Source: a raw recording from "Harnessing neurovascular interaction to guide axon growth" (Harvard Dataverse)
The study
The authors grow microvessels from human brain endothelial cells (hCMEC/D3, unlabelled) and GFP-labelled human brain vascular pericytes in a collagen/hyaluronan hydrogel inside a microfluidic device, for use as spinal cord injury scaffolds. No neurons or axons are described in this assay.

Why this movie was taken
It is one of many barrier-assay recordings, made at several stage positions per device, with or without 10 U/mL thrombin, to estimate microvessel permeability. 4-kDa FITC-dextran is perfused through the gel, outside the vessels. The file name indicates static culture (read as grown without flow) and no thrombin; day 5 per the paper. Grey is 488 nm fluorescence, which combines GFP (bright cells) and dextran (diffuse); cells or lumens that exclude dye would look dark against dyed gel. Single confocal plane, 59 frames, 61.1 s apart, 0 to 59.0 min, 0.82 µm/pixel before shrinking from 1024 to 768 px. Time 0 is the first frame; perfusion onset and pump rate are unrecorded. Smoothed, fixed contrast, gamma 0.7, not registered: gel or focus drift can shift cells or take them out of the plane. This field need not contain a lumen. Brightness is not comparable between movies.

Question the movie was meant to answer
How does dextran fluorescence change over time in the gel and inside any microvessel lumens?

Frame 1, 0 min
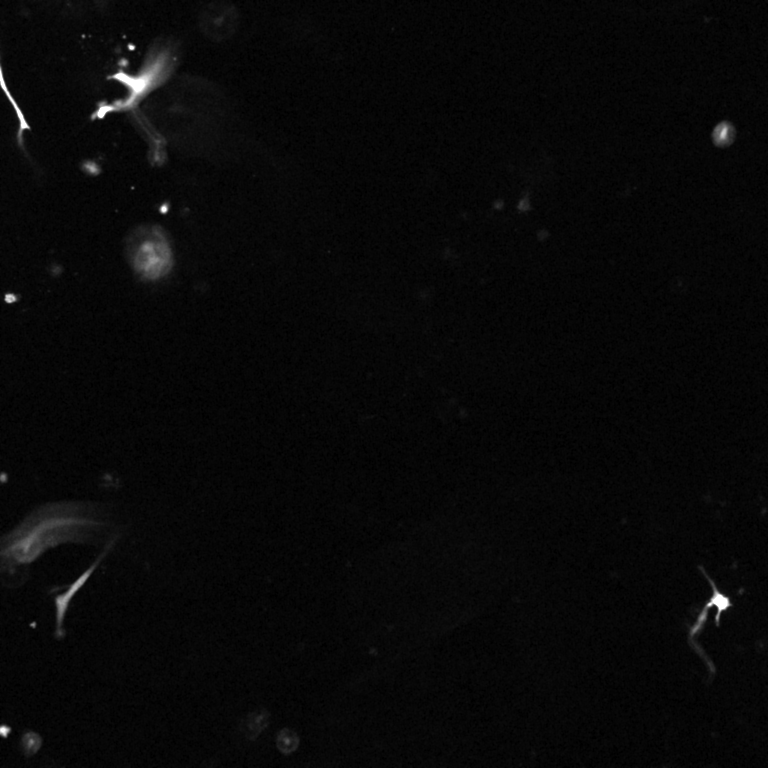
This gel culture is a simplified brain microvessel wall. The endothelial cells should form tubes whose junctions limit leakage between cells. In brain capillaries, pericytes lie against these tubes and help tighten and stabilise them through contact and signals such as PDGF-B and TGF-β. The test runs inside out: 4-kDa dextran, small enough to diffuse readily through hydrated gel, arrives from outside, and a sealed vessel should delay its entry into the lumen. Without thrombin, which opens endothelial junctions through PAR1 and RhoA-driven contraction, this field should report the resting barrier.

For now the gel contains little or no detectable dextran, since the space between cells is almost black, so the signal is essentially pericyte GFP. The pericytes are sparse and in mixed states. A few have spread, sending branched or slender processes into the matrix, while others remain round, and small bright bodies nearby may be cell fragments or blebs. One broad, curved, blurred cell could be following a vessel surface, but it could equally be a pericyte above or below the focal plane. The endothelium is unlabelled, so no lumen can be identified until dyed gel surrounds one, and pericyte contact with vessels remains unproven.

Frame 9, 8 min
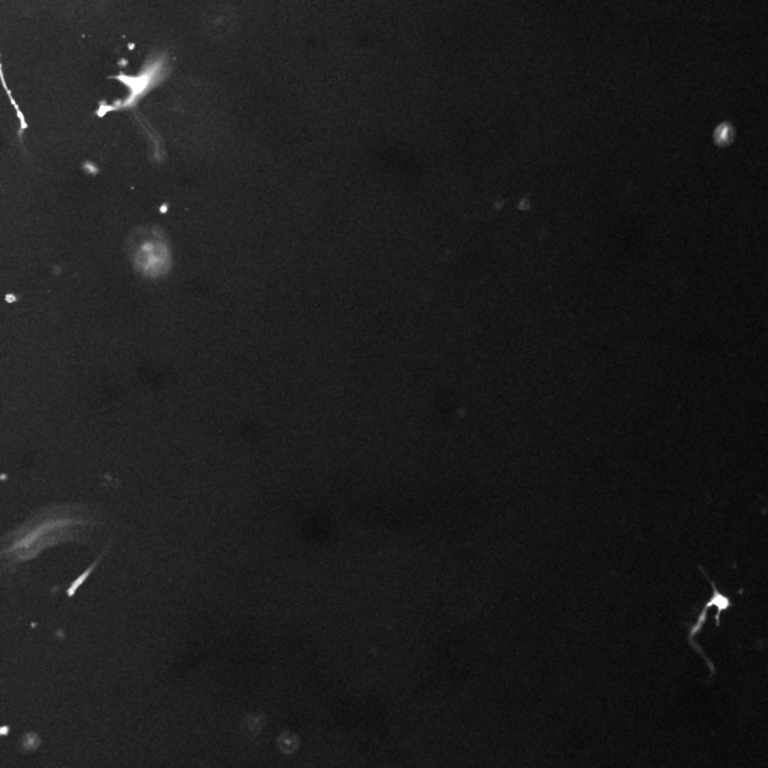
Dextran is now entering the gel. The space between cells brightens from about 2 min on the side with most of the pericytes, a minute or two later in the middle, and last on the far side. That order points to a source on the pericyte-rich side, because uneven illumination alone would not delay the dye. Small, soft dark patches emerge in the dyed gel. They are probably unlabelled endothelial cells or clusters excluding dye slightly out of focus. None forms a clear tube, so no lumen is available to test the barrier.

Two pericytes on that side change abruptly. Between about 4 and 5 min the spindle-shaped cell beneath the broad curved one loses its tapered foot: the last 15–20 µm go within a minute, while the GFP in the cell stays constant and its body brightens. Neighbouring bodies keep their focus, so the cell has probably let go of the matrix and recoiled, drawing cytoplasm inward. That speed suits adhesion failure and actomyosin tension better than crawling. By 8 min its visible length has fallen from nearly 100 to under 60 µm, though its GFP signal also drops after 6 min, so part of it may be leaving the plane. The slender process near the branched pericyte is smooth at 3 min, shows one swelling at 4 min and several by 5 min, which then change place along it, perhaps as its cytoskeleton gives way under membrane tension. Perfusion forces, medium change or light stress might explain both, but the branched pericytes stay extended, so the response is not uniform.

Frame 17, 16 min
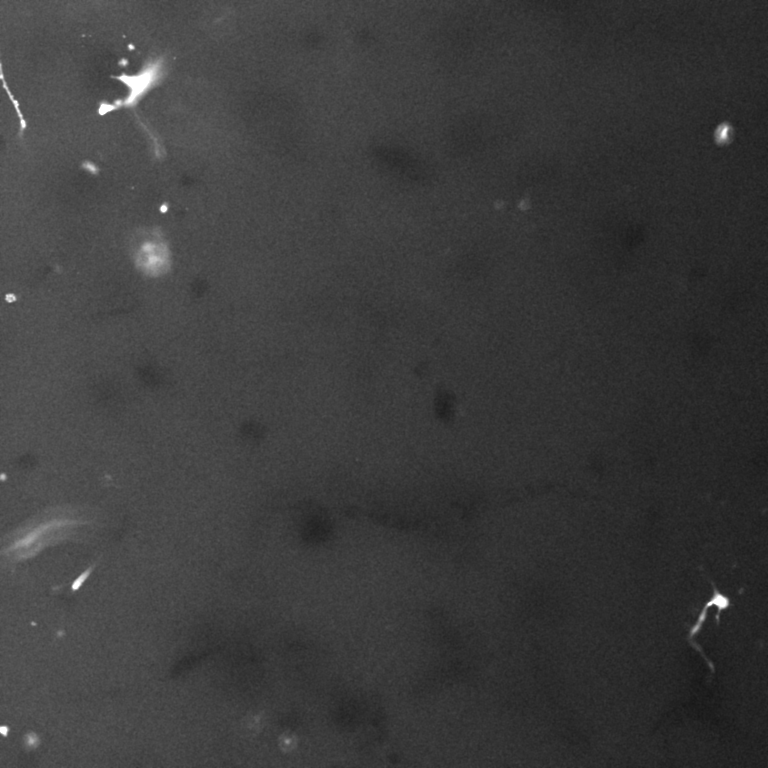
The dextran keeps loading the gel, and it now outlines the unlabelled cells by exclusion. The gel brightens steadily, still most on the side with more pericytes, and a given brightness reaches the far side about 8 min later. That is fast for diffusion alone. At the free-water rate of such a small dextran, roughly 130–150 µm²/s (PMC3821608), only a few per cent of the near-side level should have crossed some 0.7 mm by now, yet the far side shows about a third. Flow through the gel, or supply from another depth, probably carries most of the tracer. The dark patches deepen in place, so they are revealed by the dye rather than newly formed.

The clearest new structure is a thin, uneven dark strand, roughly 350 µm long, leading from a rounded patch across the middle of the field. It is probably a chain of elongated endothelial cells, perhaps an early cord or a vessel edge grazed by the focal plane. It shows no continuous walls around an interior, and out-of-focus dye would also brighten any lumen, so permeability cannot be read here.

The detached spindle pericyte shortens further, more slowly, and its blunt end shifts slightly inward. Its GFP in this plane falls too, so it may be drawing out of the plane as well as contracting. The beaded process keeps changing its swellings, while the other large pericytes hold their shape.

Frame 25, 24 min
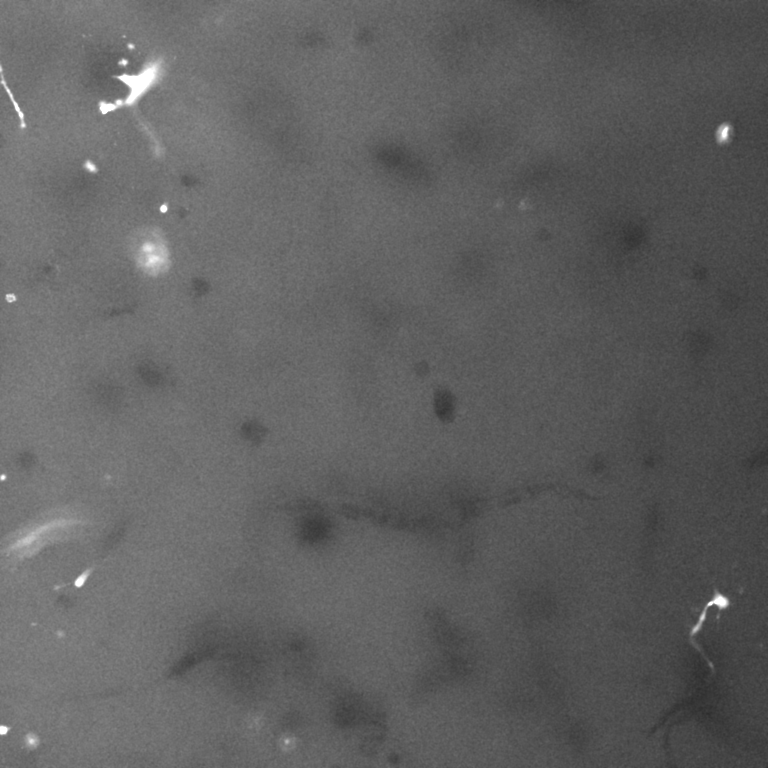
The dextran keeps filling the gel, and the far side is now clearly loaded too, although it remains dimmer. The unlabelled cells stay dark, so the tracer has not obviously entered them.

Better contrast, and perhaps a slight focus drift, since some small bodies also sharpen, bring out more of the endothelium's likely architecture. The central strand looks granular and continuous along most of its length. Near its tapering end, two thin dark edges about 8 µm apart enclose short, slightly paler slits. They could be the start of a narrow lumen, but two overlapping cell processes would look the same, and the slits are too short and faint to report dye entry. Beneath the branched pericyte on the far side, a dark cell or cluster with several thin, curved arms emerges. It is probably an endothelial cell extending sprout-like processes through the matrix. It becomes visible in place rather than growing. The pericyte's lower process ends close to it, but one plane cannot show contact.

The spindle pericyte now looks short and compact, and a thin thread links it to a small speck beside it. The thread lies where a faint side branch already ran at the start, so it is probably that branch, still anchored to the matrix and now sharper, rather than a new protrusion. The other large pericytes hold their shape.

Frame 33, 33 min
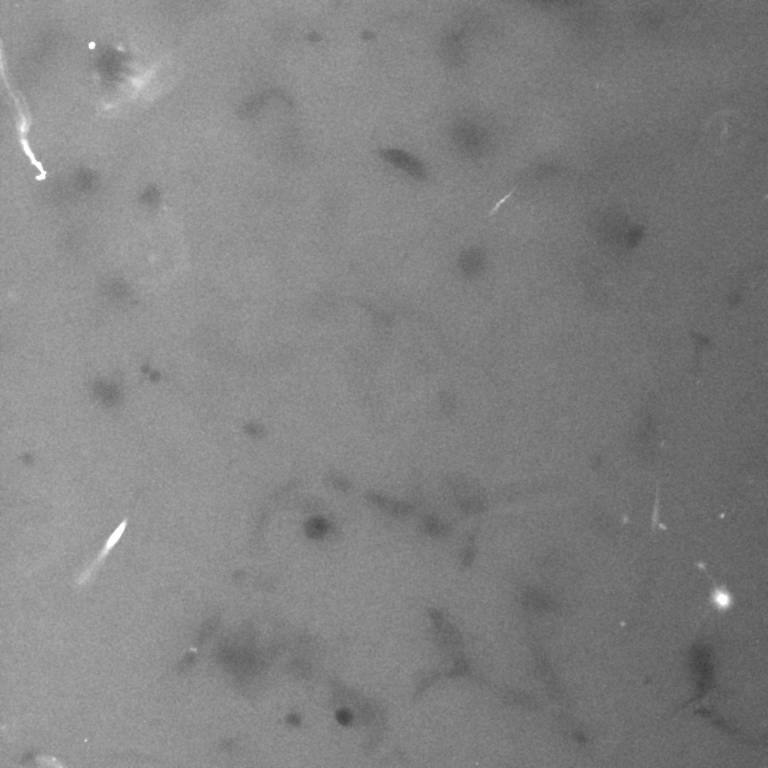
The dextran continues to load the gel, which brightens steadily from 28 to 33 min, and the unlabelled cells still exclude it. The pericytes have not remodelled in concert. Cells across the whole field, and in other fields recorded in the same series, change together between about 26.5 and 28.5 min and then change only slowly, so the focal plane has moved to another depth.

That plane shows more of the cells' three-dimensional reach. The near spindle pericyte lies obliquely in the gel and spans roughly 90 µm here, so its compact outline before the jump was partly tilt. Its lost foot does not reappear, and this field-wide jump is unlike the change at 4 to 5 min, when only neighbouring cells on one side altered. The beaded process belongs to a longer, thicker, hooked extension. The far pericyte's apparent rounding is probably its arms leaving the plane. The near branched pericyte blurs too and leaves a ragged dark cell in the hollow of its arms. That closeness makes it a candidate for pericyte–endothelial contact, although one plane cannot prove touching.

The central strand now appears as separate segments, with a faint arm curving past the rounded cell, and a branched cell lies below it. These are probably endothelial cells in a loose, multilevel network, still without a recognisable lumen.

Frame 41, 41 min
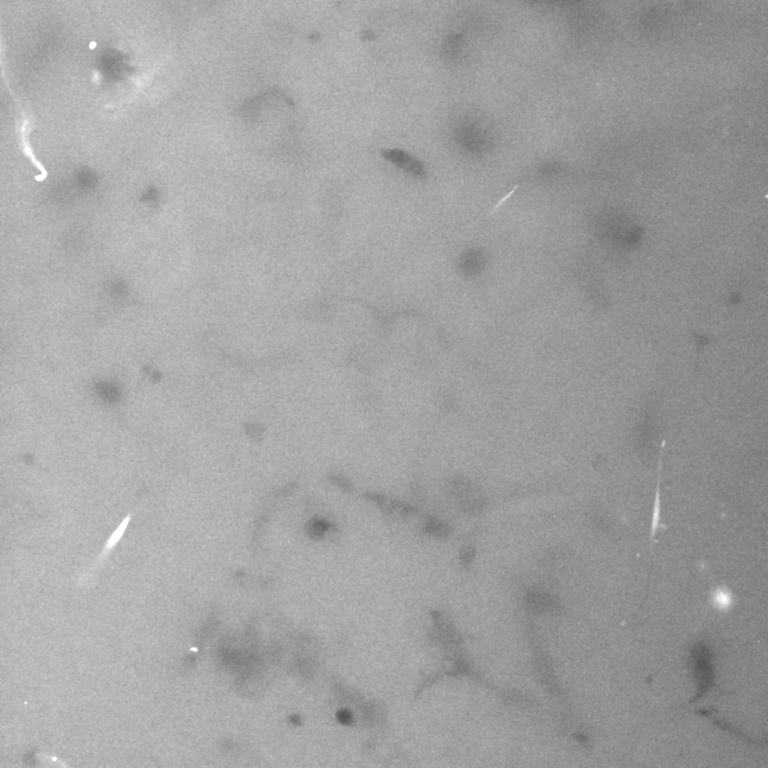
The dextran is still accumulating in the gel, with no plateau yet: both sides brighten steadily from 33 to 41 min, and the far side stays dimmer. Most unlabelled cells keep the same contrast against the gel. The rounded cell beside the strand grows somewhat paler, but slow focus drift could do this, so it is not evidence of uptake or leak.

A slender pericyte above the rounded far one comes into view as a spindle about 110 µm long. It tapers to a bright thread at its upper end and continues below as a thin dark line that excludes dye. Its visible body lengthens by some 60 µm in 8 min, too fast for likely protrusion. Over the same period the rounded pericyte blurs and its small satellites fade, while a GFP body brightens beside the near branched pericyte. Slow focus drift explains all of these better; indeed an overlapping field at a neighbouring depth shows the same spindle already long at 28 min.

Two faint, shallow arcs also emerge above the central strand. They are thin cell processes, but their identity is open: in that overlapping field a GFP pericyte lies along one of them, so the arc may be a GFP-poor part of that cell, or a process on which it rests. They are not clearly paired walls around a lumen, so the resting barrier remains untested here.

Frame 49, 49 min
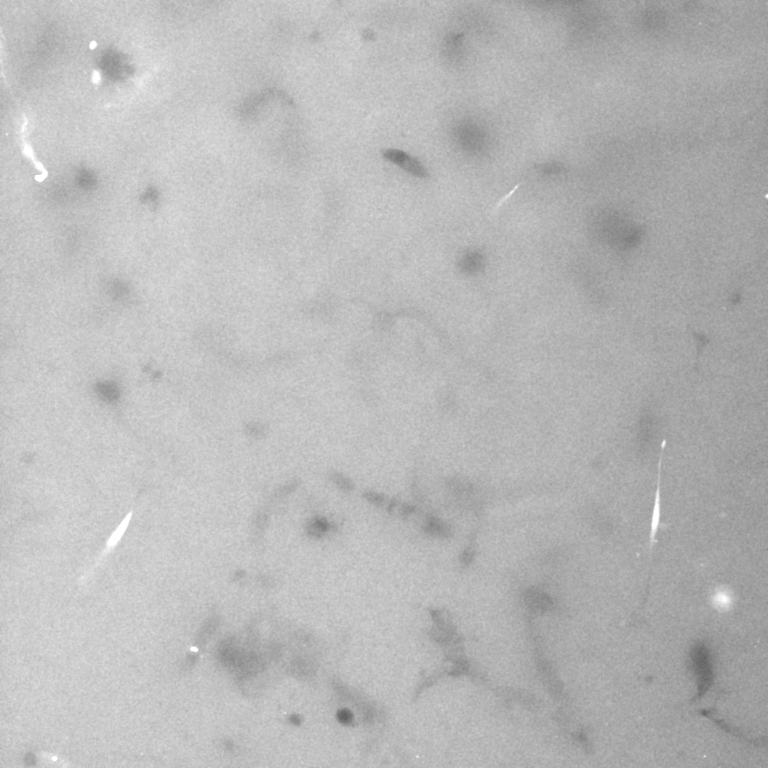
The dextran is still loading the gel, but more slowly. Brightness rises gradually from 41 to 49 min on both sides, and the far side closes in, from about two thirds to three quarters of the near side. A given level crosses some 0.7 mm in roughly 10 to 15 min, too fast for diffusion from the near side alone, so flow through the gel or supply from another depth probably still dominates. The lack of a plateau then suggests that the incoming dye is still rising.

The unlabelled cells hold their positions and stay darker than the gel. That fits intact membranes and little bulk uptake, with the compact rounded cell near the lower cluster excluding dye most clearly. The isolated spindle-shaped cell now shows a tapered outline and a darker spot, perhaps its thickest part, but small focus drift could reveal this.

The pericytes show no clear crawling or contraction. Their faintest processes and satellites lose contrast against the brighter dye, which need not mean retraction. One arc above the central strand is easier to follow, yet no paired walls enclose a lumen, so the endothelial barrier remains unmeasured here.

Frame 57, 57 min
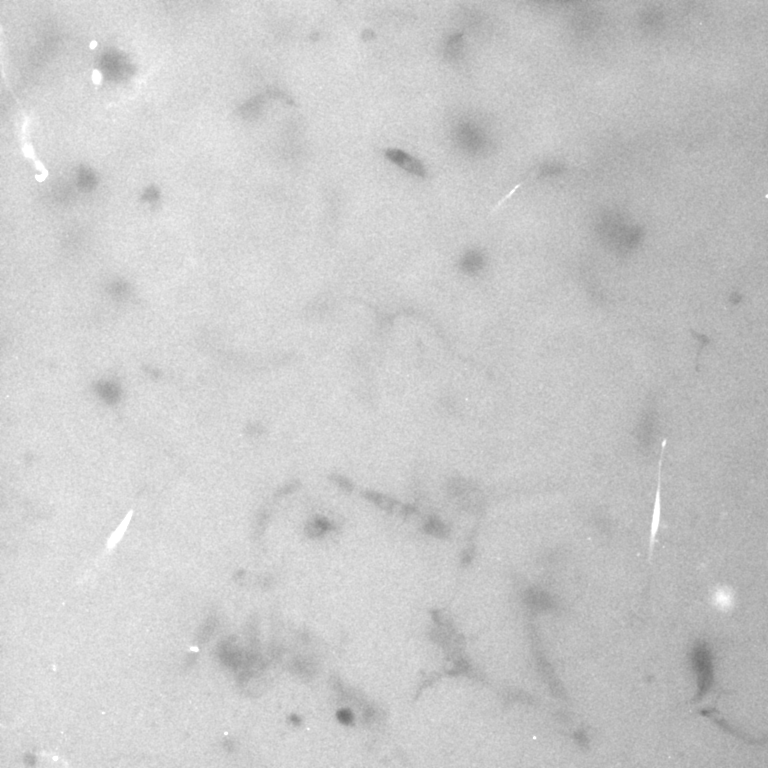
The dextran is still loading the gel near the end of the recording. Both sides brighten gradually from 49 to 57 min, the near side now more slowly than the far side, which still lags, so the tracer has not equilibrated across the field. The unlabelled cells hold their positions and shapes and remain darker than the gel, which still gives no sign of bulk dye uptake.

The pericytes' cell bodies also stay put. The lower process of the near spindle remains as a faint bright tail, little changed after its earlier fading. Below the far spindle, the thin line stays darker than the gel, as it has since it came into view, so nothing has retracted there. It is probably part of the same pericyte: a thin process excludes dextran but, when just outside the focal plane, adds little GFP, and an overlapping field at another depth shows bright GFP along much of the same line.

The arcs and central strand persist without paired walls enclosing a lumen. This field therefore reports gel loading, but not the resting endothelial permeability.

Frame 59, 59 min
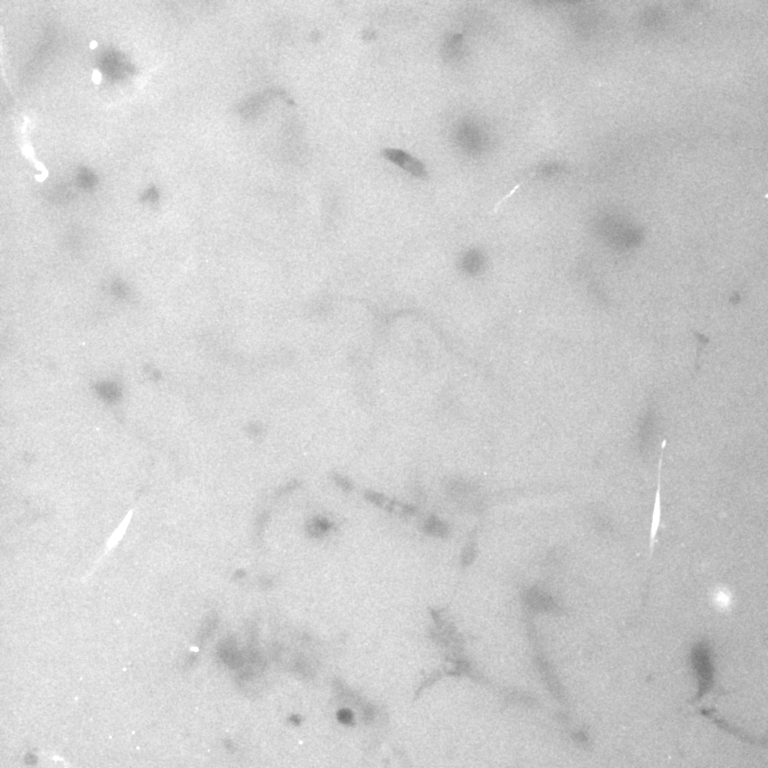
The dextran is still loading the gel when the recording ends. The gel brightens slightly over these two minutes, the far side remains dimmer, at roughly four fifths of the near side, and the unlabelled cells still exclude the tracer.

The cells do not visibly change. The near spindle pericyte keeps its faint lower process, and small differences in its sharpness between 57 and 59 min are no larger than image noise. The branched unlabelled cell and the central strand also hold their form. Beneath the far spindle pericyte, the thin dark line still fits a process of that cell which excludes dextran while adding little GFP at this depth, though an adjoining unlabelled process is possible.

After the early foot release and beading of two near-side pericytes, the field documents tracer loading around largely stationary cells. Without an identifiable lumen, it cannot distinguish a tight endothelial barrier from a leaky one.

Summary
In this brain microvessel model, endothelial junctions should limit dextran entry into lumens, while pericytes normally stabilise the wall. At 0 min the gel is nearly dye-free and only pericyte GFP is evident. Dextran brightens the gel from about 2 min and keeps rising to 59 min, first and most strongly on the side with most pericytes. Levels cross some 0.7 mm in about 8–15 min, too fast for diffusion alone, so flow through the gel or supply from another depth probably contributes. The unlabelled, probably endothelial, cells become visible by excluding dye: a central strand by 16 min, then branched cells and faint arcs. These are revealed rather than newly grown. At 4–5 min one near-side pericyte probably releases its foot and recoils, and a neighbouring process becomes beaded, while other cells stay sharp and still. By contrast, the field-wide change at 26.5–28.5 min is a focus jump, and the far spindle pericyte's later "lengthening" is focus drift. After 28 min cell bodies stay put, with no convincing crawling or contraction.

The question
Partly answered. The gel result is clear: dextran rises from near-black at 0 min through 16, 33 and 49 min to its brightest at 59 min. Loading slows after about 41 min but reaches no clear plateau, and the far side closes from about a quarter of the near-side level at 8 min to about four fifths at 59 min. The lumen result is missing. The nearest candidate is a pair of thin dark edges, about 8 µm apart, around short slits near the strand's tapering end at 16–26 min. They are too faint and broken to be read as a lumen and are lost at the focus jump, so there is no inside compartment to compare with the gel. Dark cells show dye exclusion by cell bodies, not junctional tightness. The rounded cell beside the strand grows paler, but focus drift is the likelier cause. Permeability cannot be estimated here, and the focus jump and display gamma also limit reading of rates from brightness. The field does not show whether the untreated barrier is tight or leaky.

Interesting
First, the central strand and branched cells may form a loose multilevel network of endothelial cords before lumens open. Confidence is moderate for elongated, process-bearing cells and low for cords. The arcs are less certain, since an overlapping field at another depth shows a GFP pericyte along one of them. Z-stacks with CD31, VE-cadherin and podocalyxin would test identity, junctions and lumens.

Second, the foot release and beading come within about 3 min of detectable dye, in two pericytes on the side where dye arrives. Confidence is moderate that the shape changes are real, because GFP was conserved as the foot was lost and neighbours kept their focus. Confidence is low that perfusion caused them, since light stress or chance remain possible. Perfusion without dextran, and illumination without perfusion, both with z-stacks, would separate these.

Third, pericytes range from rounded to long spindles, and the two spindles at 49–59 min have no obvious vessel beside them, whereas the near branched pericyte curves around a dark cell. Recruitment may therefore vary between cells. Confidence is moderate for varied shape, low for uneven recruitment. Stacks with endothelial labelling and PDGFR-β inhibition would test this.

